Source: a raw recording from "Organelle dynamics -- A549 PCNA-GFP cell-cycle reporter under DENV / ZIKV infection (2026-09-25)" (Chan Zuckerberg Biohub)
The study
Live A549 human lung adenocarcinoma cells, endogenously tagged with PCNA-GFP, were filmed uninfected or after Dengue or Zika virus infection (MOI 5), with 33 fields per condition, on a correlative label-free and light-sheet microscope. Seeding was 70,000 cells per well.

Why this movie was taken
It is one of many recordings in a survey of cell dynamics under infection, and serves as an uninfected comparison; it was not chosen for what it shows. Left panel: fluorescence, white = PCNA-GFP, a cell-cycle reporter that marks DNA replication foci in S phase. Right panel: label-free phase of the same field, one plane. There are 91 frames, 30 min apart, from 3 to 48 h after the other wells were infected; this well received no virus. Scale 0.227 µm per pixel. Fluorescence is a projection that may not span the whole cell depth, reduced in size and shown at gamma 0.55 with fixed contrast, so grey level is not linear in intensity and the brightest parts can saturate. Bleaching, drift and focus are uncorrected. Fields of one well can overlap, so they are not independent replicates. Machine-predicted nucleus and membrane channels are not shown.

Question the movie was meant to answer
Without infection, how do the PCNA signal, the cell cycle and the look of the cells behave over these 45 h?

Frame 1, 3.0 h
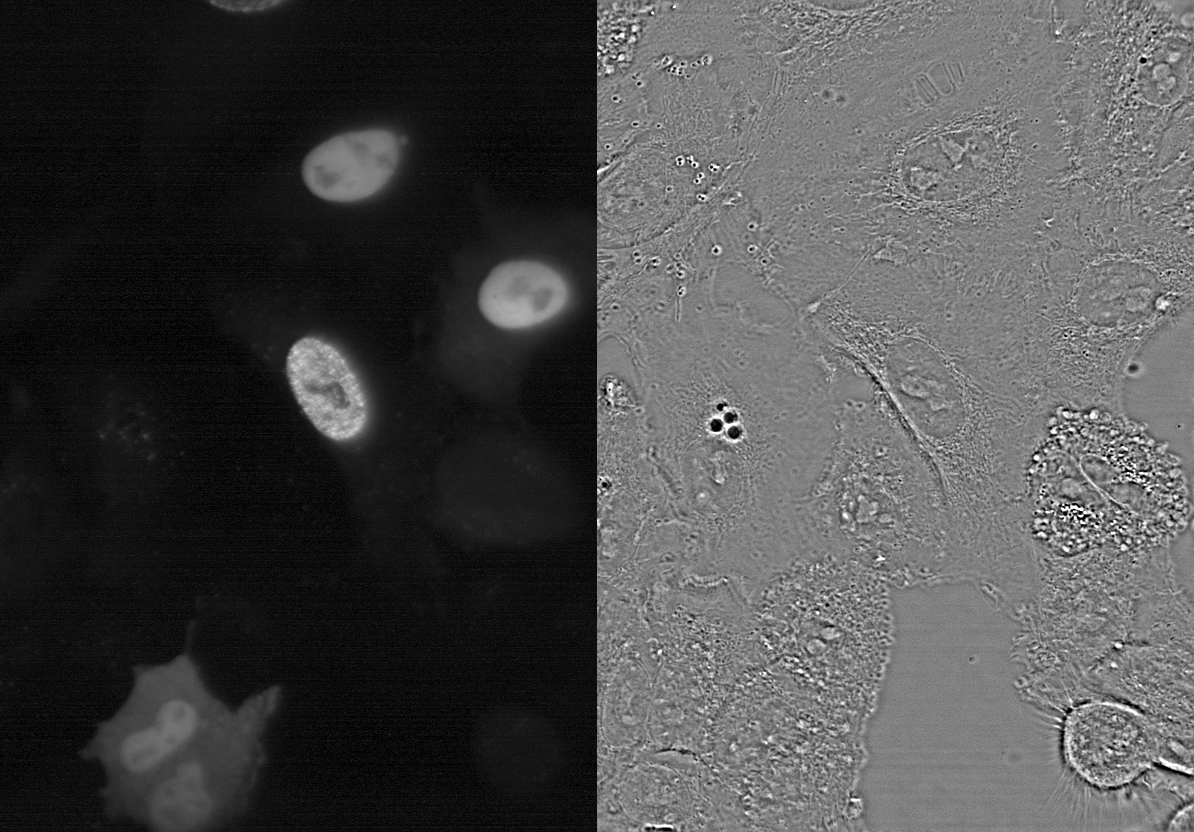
These A549 lung epithelial cells are proliferating with no virus present, so the movie asks how the cell cycle and cell appearance behave on their own. PCNA is the sliding clamp that encircles DNA and tethers polymerases. Outside S phase it is mostly free in the nucleoplasm; during replication it loads at clusters of forks, so the GFP tag shows foci. In other cells these progress from many fine foci early in S to fewer, larger ones late.

The population is unsynchronised. One central nucleus is replicating: fine PCNA foci fill the nucleoplasm and spare the nucleolus, suggesting early to mid S. A nucleus cut by the field's edge also looks speckled. Two neighbours hold smooth PCNA around dark nucleoli, so they are in G1 or G2, which one frame cannot separate. Near the gap in the monolayer, PCNA fills the cytoplasm around a dumbbell-shaped nucleus and a second nucleus just below it; recent division, binucleation or stress are all possible.

Many cells visible in phase have little PCNA signal, perhaps because they are quiescent or express little tagged protein. Most are spread flat, but one is rounded with radial retraction fibres and only dim, diffuse PCNA, either mitotic or poorly attached. Elsewhere two nuclei with large nucleoli lie side by side, split by a thin line that is probably a cell border, in cytoplasm packed with vesicles and edged with blebs. So vesicle-rich, blebbed cells occur without infection, and nothing here shows they are dying.

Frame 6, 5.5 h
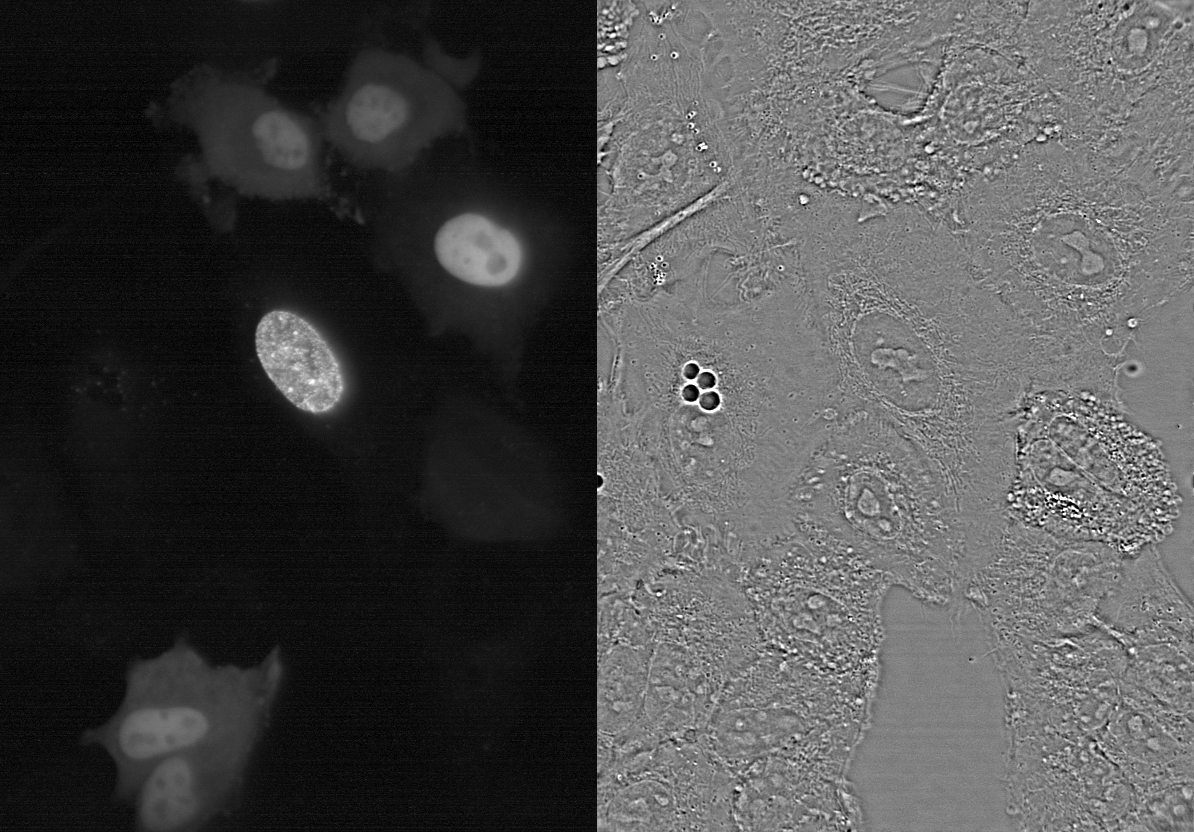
The smooth-nucleus cell nearest the top divided, so its diffuse PCNA at 3.0 h was G2. Its nucleus was intact at 4.0 h; by 4.5 h the cell had rounded up on retraction fibres and PCNA had spread evenly through it, as expected once the nuclear envelope breaks down. Two daughters were present by 5.0 h, and by 5.5 h they were flattening, with PCNA concentrating in re-formed nuclei but still plentiful in the cytoplasm, so import is probably incomplete.

The two nuclei beside the gap may be slightly older sisters. The dumbbell-shaped one has relaxed into a smooth oval, and its PCNA has risen a little relative to the cytoplasm since 3.0 h, as in early G1. That rise is much slower than in the new daughters, so recent division is favoured but not shown. The earlier rounded cell was gone by 3.5 h, with flat cells and a blebbed margin in its place, consistent with mitotic exit or respreading.

The central nucleus is still replicating: its foci have become coarser and brighter and now obscure the nucleolar gap, suggesting progress toward mid S. The other smooth nucleus remains unchanged, G1 or G2.

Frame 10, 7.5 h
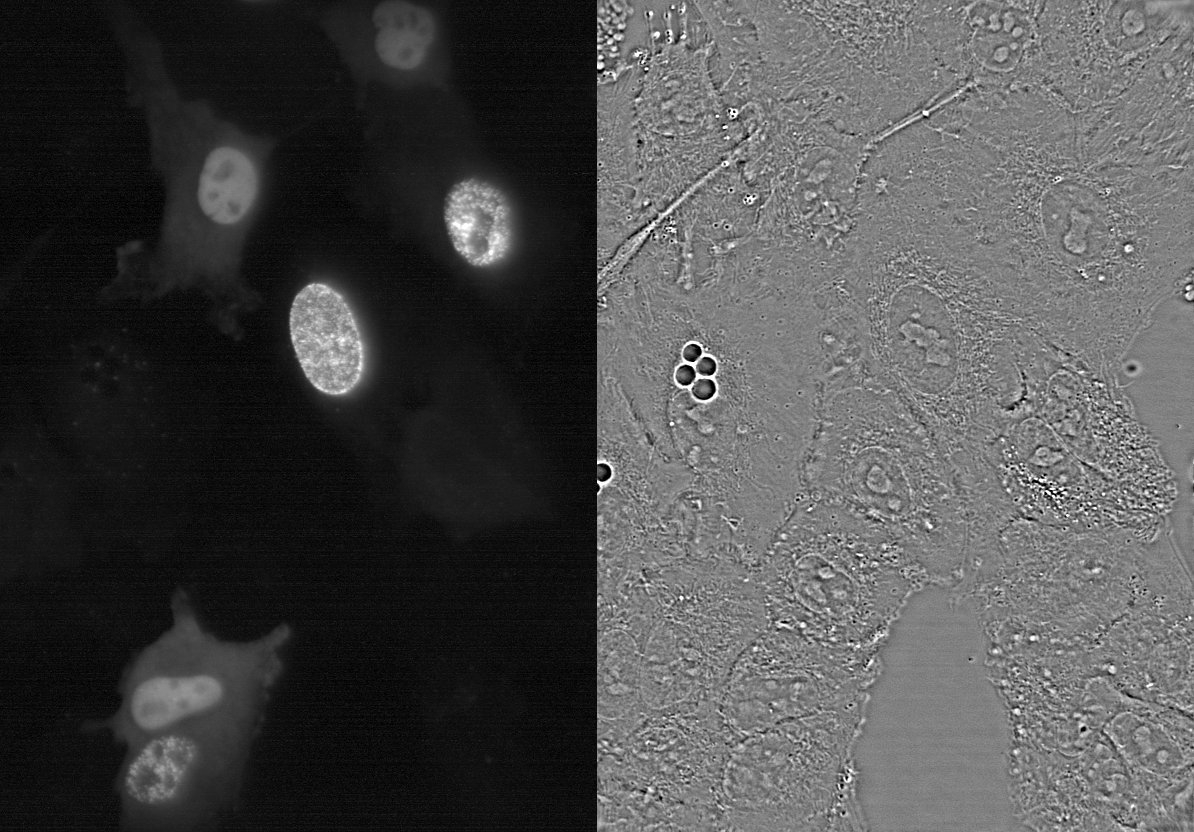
Two nuclei entered S phase between 6.5 and 7.0 h: their smooth PCNA broke into many foci with darker nucleoplasm between, as the clamp loaded from the soluble pool onto replication sites. The bright nucleus near the central one was therefore in G1, not G2. The central nucleus was already finely focal, so a change of focus is unlikely to explain this.

The second is the lower of the nuclei beside the gap, now clearly a pair. Its partner stays smooth through 7.5 h. Nuclei sharing cytoplasm usually start replication together, so these are probably adjacent cells, though the boundary is unclear. Entry into S here still allows a division some hours before 3.0 h, followed by a short G1, while the bright cytoplasm shows that PCNA import can stay incomplete well into interphase.

The central nucleus is at least 4.5 h into S, with dense foci and a bright rim, suggesting mid S. The new daughters crawl apart, joined by a thinning strand, perhaps an unsevered intercellular bridge or retraction fibre. The lower daughter's nucleus enlarges and brightens, consistent with continued PCNA import in early G1.

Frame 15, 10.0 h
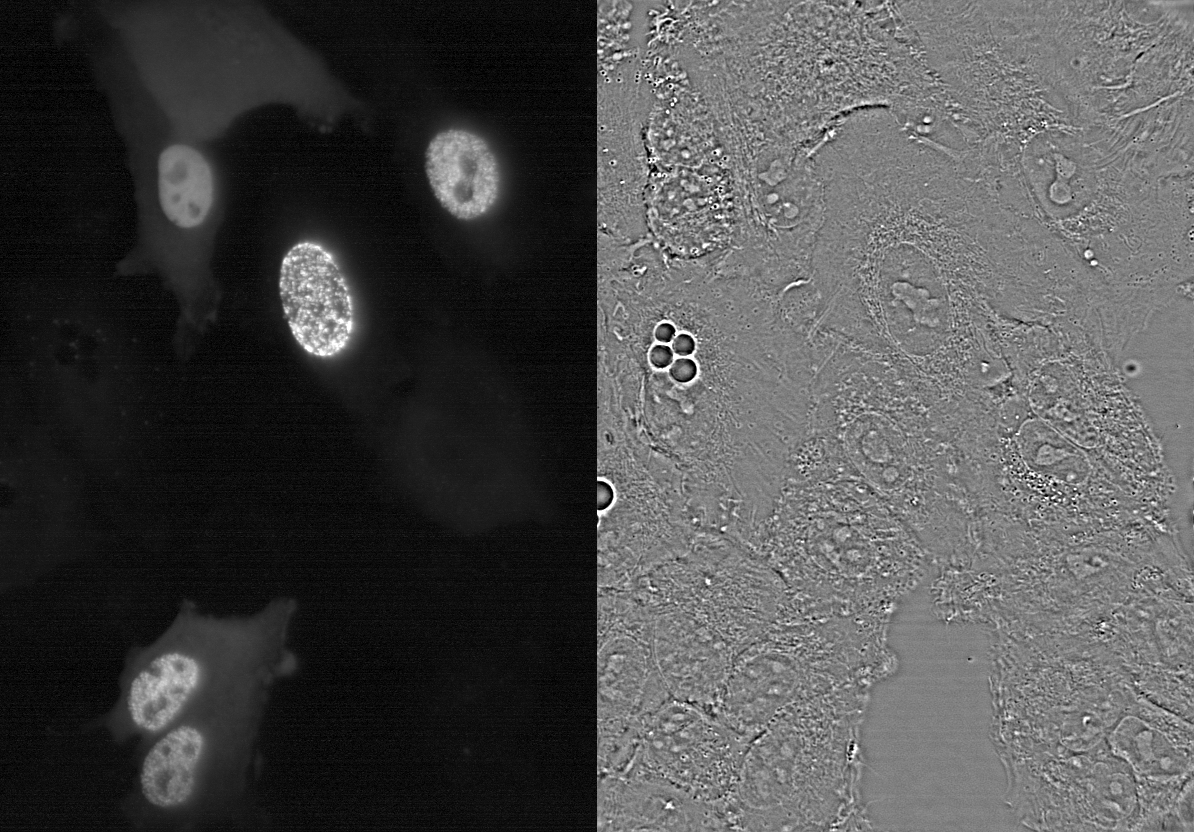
The partner beside the gap has now entered S phase: its PCNA was smooth at 7.5 h and focal by 8.0 h, roughly an hour after its neighbour. This near-synchrony fits sister cells with similar G1 lengths, but such a short lag makes my argument against a shared cytoplasm less secure.

The three replicating stages now separate clearly. In the right-hand nucleus, the initial clumped foci have become finer and more even around clear nucleoli as the nucleus enlarges, consistent with more early-S domains firing. The central nucleus, at least 7 h into S, has sharper, more discrete foci, many at its periphery, suggesting mid to late S and replication of peripheral heterochromatin. The lower daughter remains smooth, so its G1 has lasted at least 5 h.

A PCNA-bright cell at the top edge probably divides. Its nucleus is still bright against dim cytoplasm at 8.5 h; at 9.0 h PCNA fills a cell retracting on fibres, as after envelope breakdown; at 9.5 h a compact, blebbing body remains, and it respreads by 10.0 h. Only part of it is in the field, so I cannot count daughters. A PCNA-dim cell rounded at 8.5-9.0 h and was two apposed bodies by 9.5 h, probably also a division. If so, dim PCNA need not mean quiescence.

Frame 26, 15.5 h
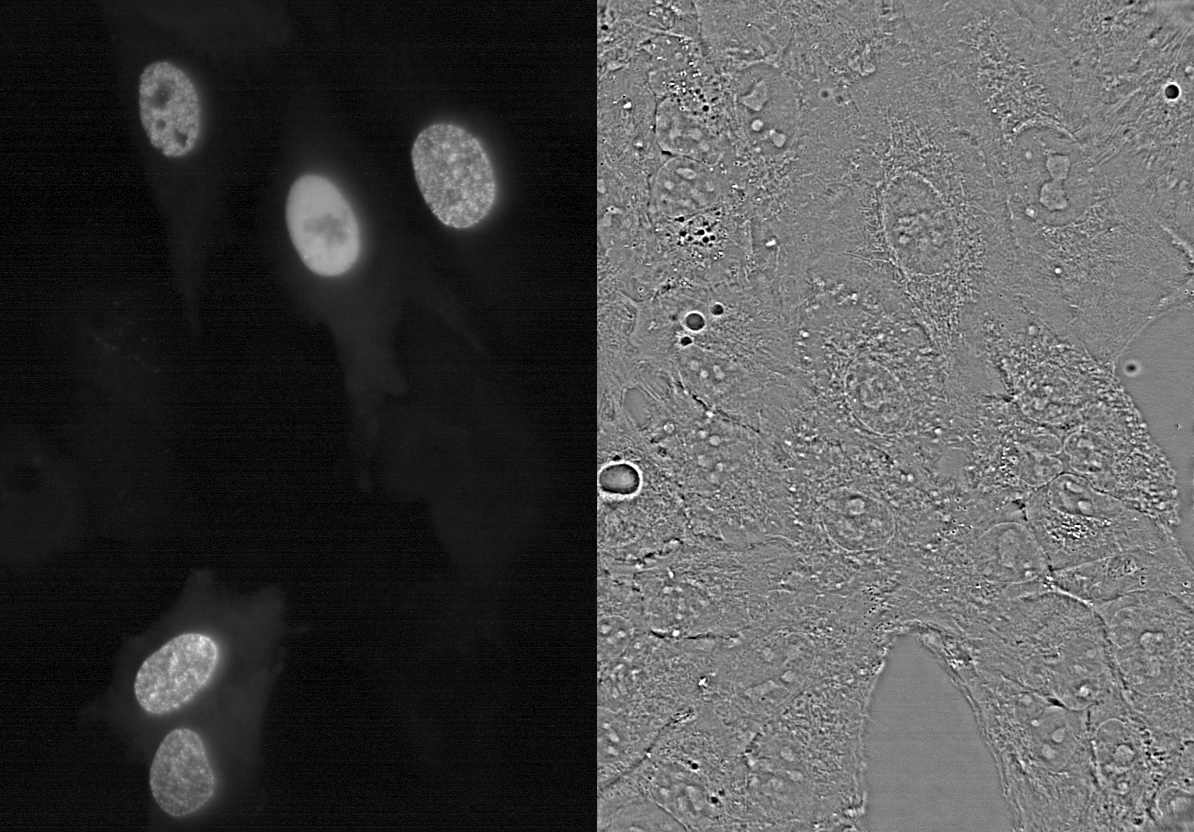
The central cell has finished replicating and entered G2. By 11.0 h its PCNA sat in large, bright late-S foci; by 12.0 h only a few remained in a smooth nucleoplasm, and by 13.0 h almost none, as clamps unloaded from the last replicated domains. It was already in S at 3.0 h, so its S phase exceeded 8 h.

The lower daughter from the 5.0 h division began replicating between 11.5 and 12.0 h, giving a G1 of about 6-7 h. The right-hand nucleus, over 8 h into S, has enlarged, and foci now obscure its nucleoli and mark its rim, suggesting mid S. The pair beside the gap is still replicating.

The two apposed, vesicle-packed PCNA-dim cells flattened, rounded together by 13.0 h, became four bodies by 13.5 h and had flattened by 14.5 h. Their near-synchronous divisions suggest sisters, and show that neither dim PCNA nor a heavy vesicle load means arrest; low tagged expression is likelier. A droplet-bearing cell on the left also divides: it is rounded on retraction fibres at 13.0 h, blebbing at 13.5 h, and by 14.0-14.5 h two nuclei lie on either side of a new border, with the largest droplets on one side.

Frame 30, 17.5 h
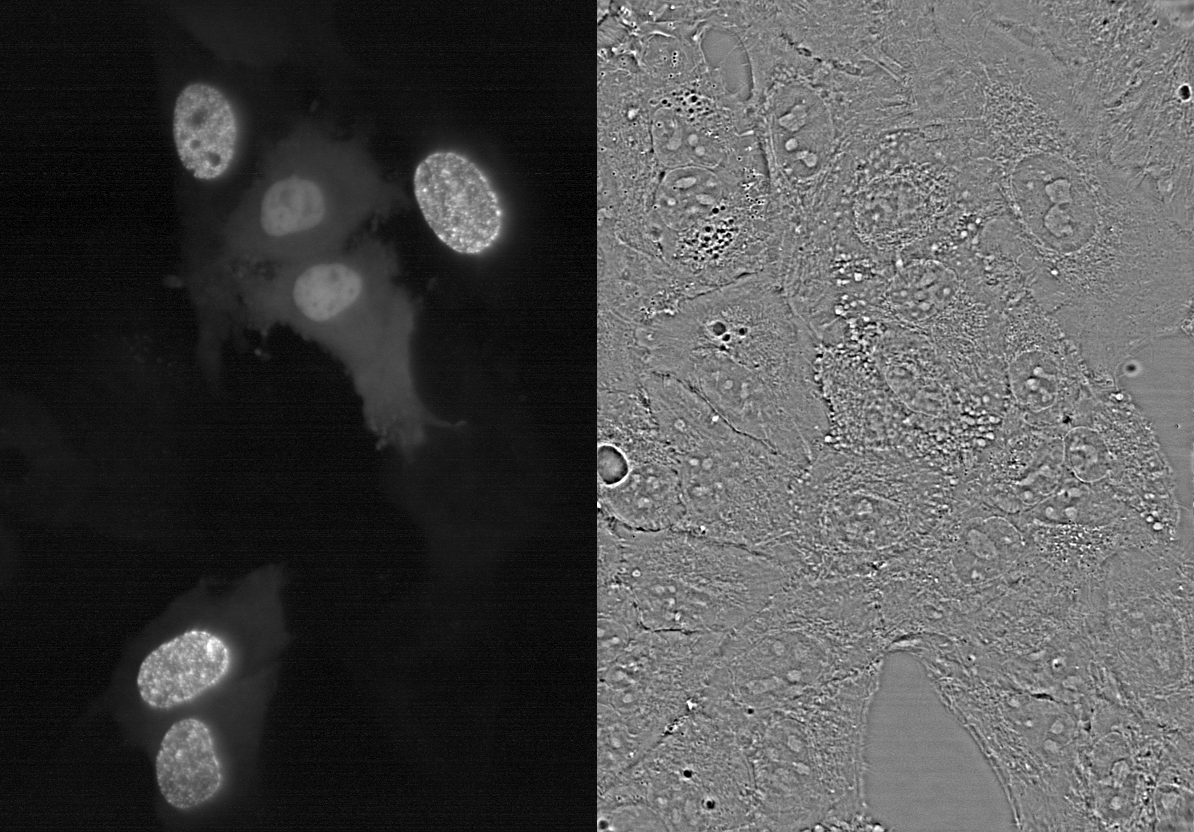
The central cell leaves G2 and divides, completing the sequence it began in S phase. Its nuclear envelope broke down between 15.5 and 16.0 h: PCNA spilled evenly through the retracting cell, and the nuclear signal fell mainly through dilution. At 16.5 h the rounded cell carries a dark bar, probably the metaphase plate, with condensed chromosomes excluding PCNA. Two daughters with re-formed nuclei are present by 17.0 h and spreading by 17.5 h, with nuclear PCNA beginning to rise. Counted from the collapse of its late-S foci at 11.5-12.0 h, G2 lasted about 3.5-4.5 h, or roughly 3 h from the last faint foci; breakdown to nuclear re-formation took 0.5-1.5 h.

The PCNA-dim cell below retracted at 16.0 h, was a lobed, blebbing body at 16.5 h, then respread by 17.0 h with a seam between what look like two cells. Recovery argues against apoptosis and favours cytokinetic blebbing. A left-edge cell rounded only at 16.0 h; its fate is unclear.

The right-hand nucleus, over 10 h into S, now has sharper interior and rim foci, suggesting mid to late S. The pair beside the gap and the earlier daughter keep replicating.

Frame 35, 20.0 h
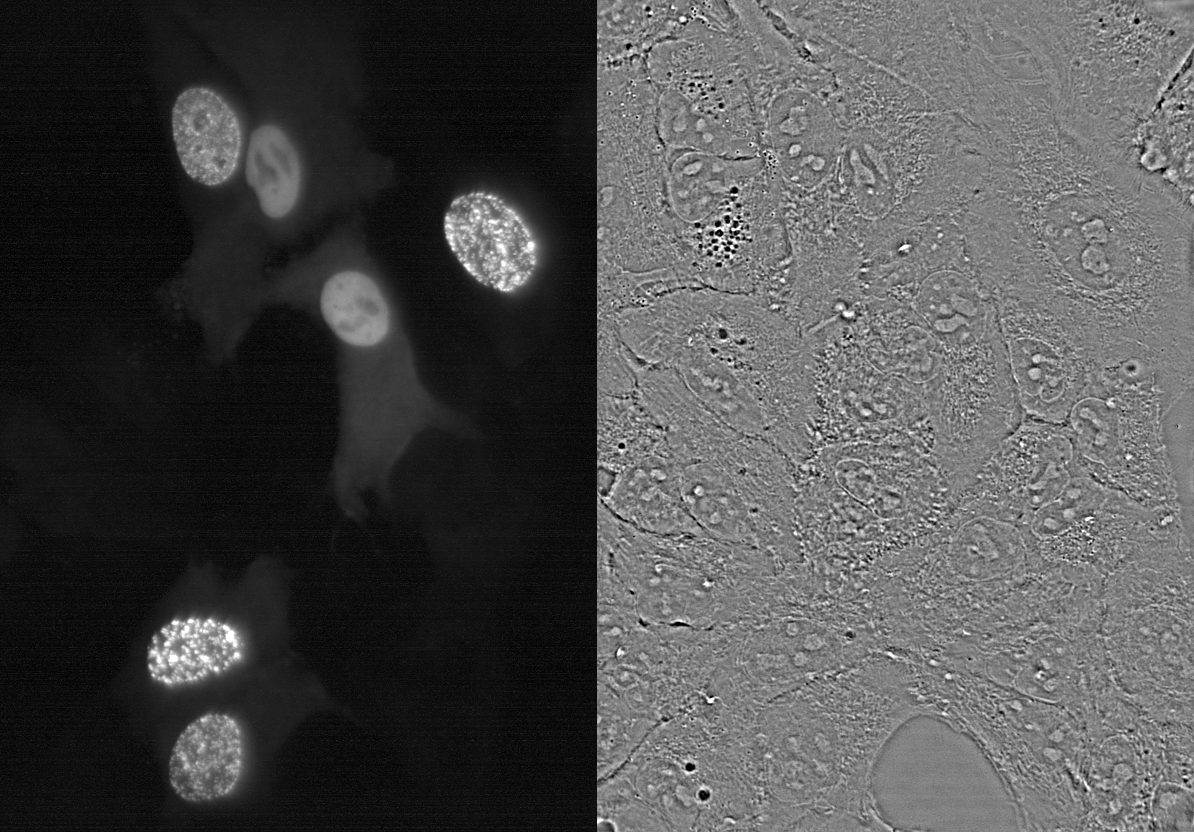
Both daughters of the central cell are rebuilding interphase nuclei in early G1. As they spread, their nuclei enlarge and their PCNA brightens relative to the cytoplasm, consistent with continued import. Smooth nucleoplasm around clear nucleoli shows no loading onto replication sites 3 h after the nuclei re-formed.

The upper nucleus beside the gap has gathered PCNA into large, bright foci, typical of late S, while its neighbour keeps finer ones. The upper one began S later, so unless they swapped places it has overtaken its neighbour, which favours separate cells over a shared cytoplasm. The right-hand nucleus also develops coarser foci and a beaded rim, now about 13 h into S and apparently approaching late S. The earlier daughter, 8-9 h into S, has foci encroaching on its nucleoli, suggesting mid S.

A PCNA-dim cell, flat at 18.0 h, was rounded at 18.5 h, two bodies at 19.0 h and respreading by 19.5 h: a rapid division. Cells also advance into the gap, shrinking it.

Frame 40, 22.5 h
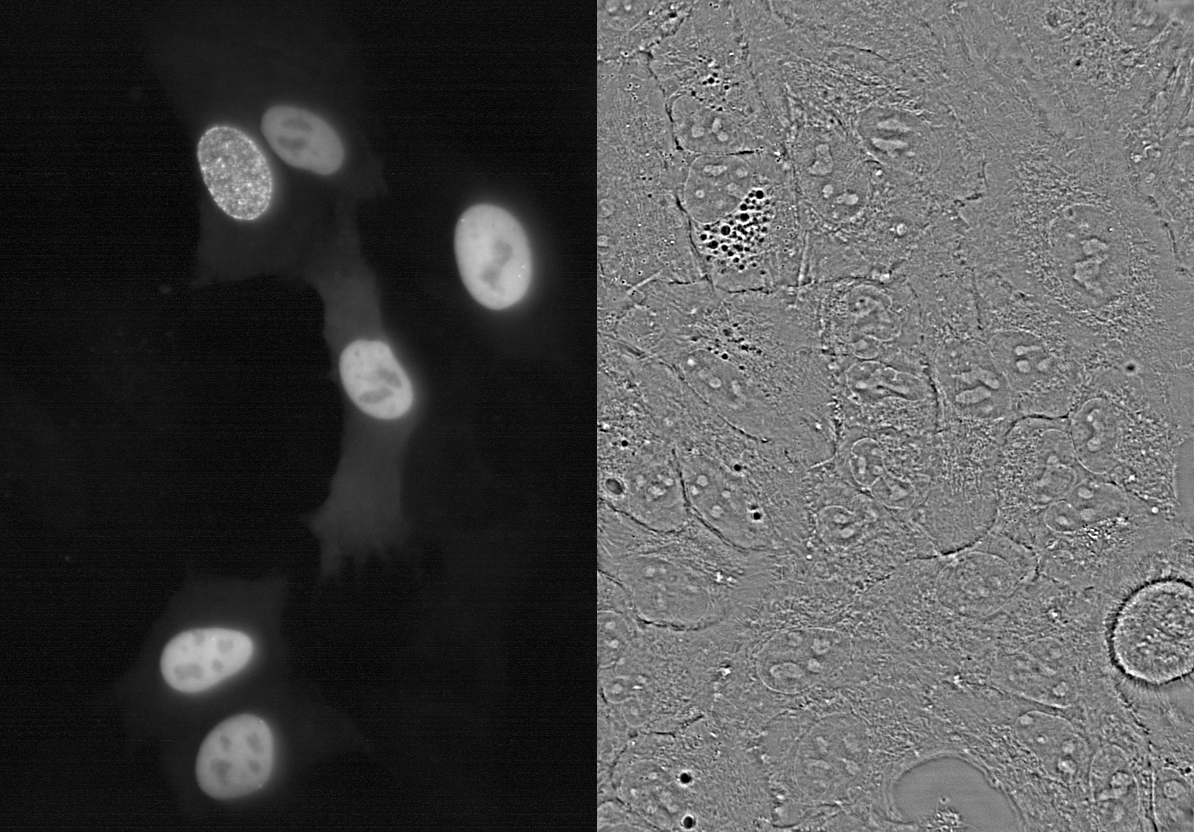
Three nuclei complete replication and enter G2. The upper nucleus beside the gap goes from bright late-S foci to smooth PCNA between 20.5 and 21.0 h; its neighbour and the right-hand nucleus follow between 21.5 and 22.0 h, giving S phases of about 13, 15 and 15 h. The upper nucleus finishing first despite starting later further favours separate cells over a shared cytoplasm.

In the last two, PCNA first concentrates into fewer, larger foci against darker nucleoplasm. The nucleoplasm then brightens and dark nucleoli reappear within one frame, as unloaded clamps rejoin the soluble pool. The right-hand nucleus keeps a few small, mostly peripheral foci to 22.5 h, probably the last domains being completed.

The earlier daughter, about 11 h into S, develops a beaded rim, suggesting mid S. The central cell's daughters stay smooth, in G1 for at least 5 h. A PCNA-dim cell at the right edge rounds between 22.0 and 22.5 h, probably entering mitosis, and the gap keeps closing.

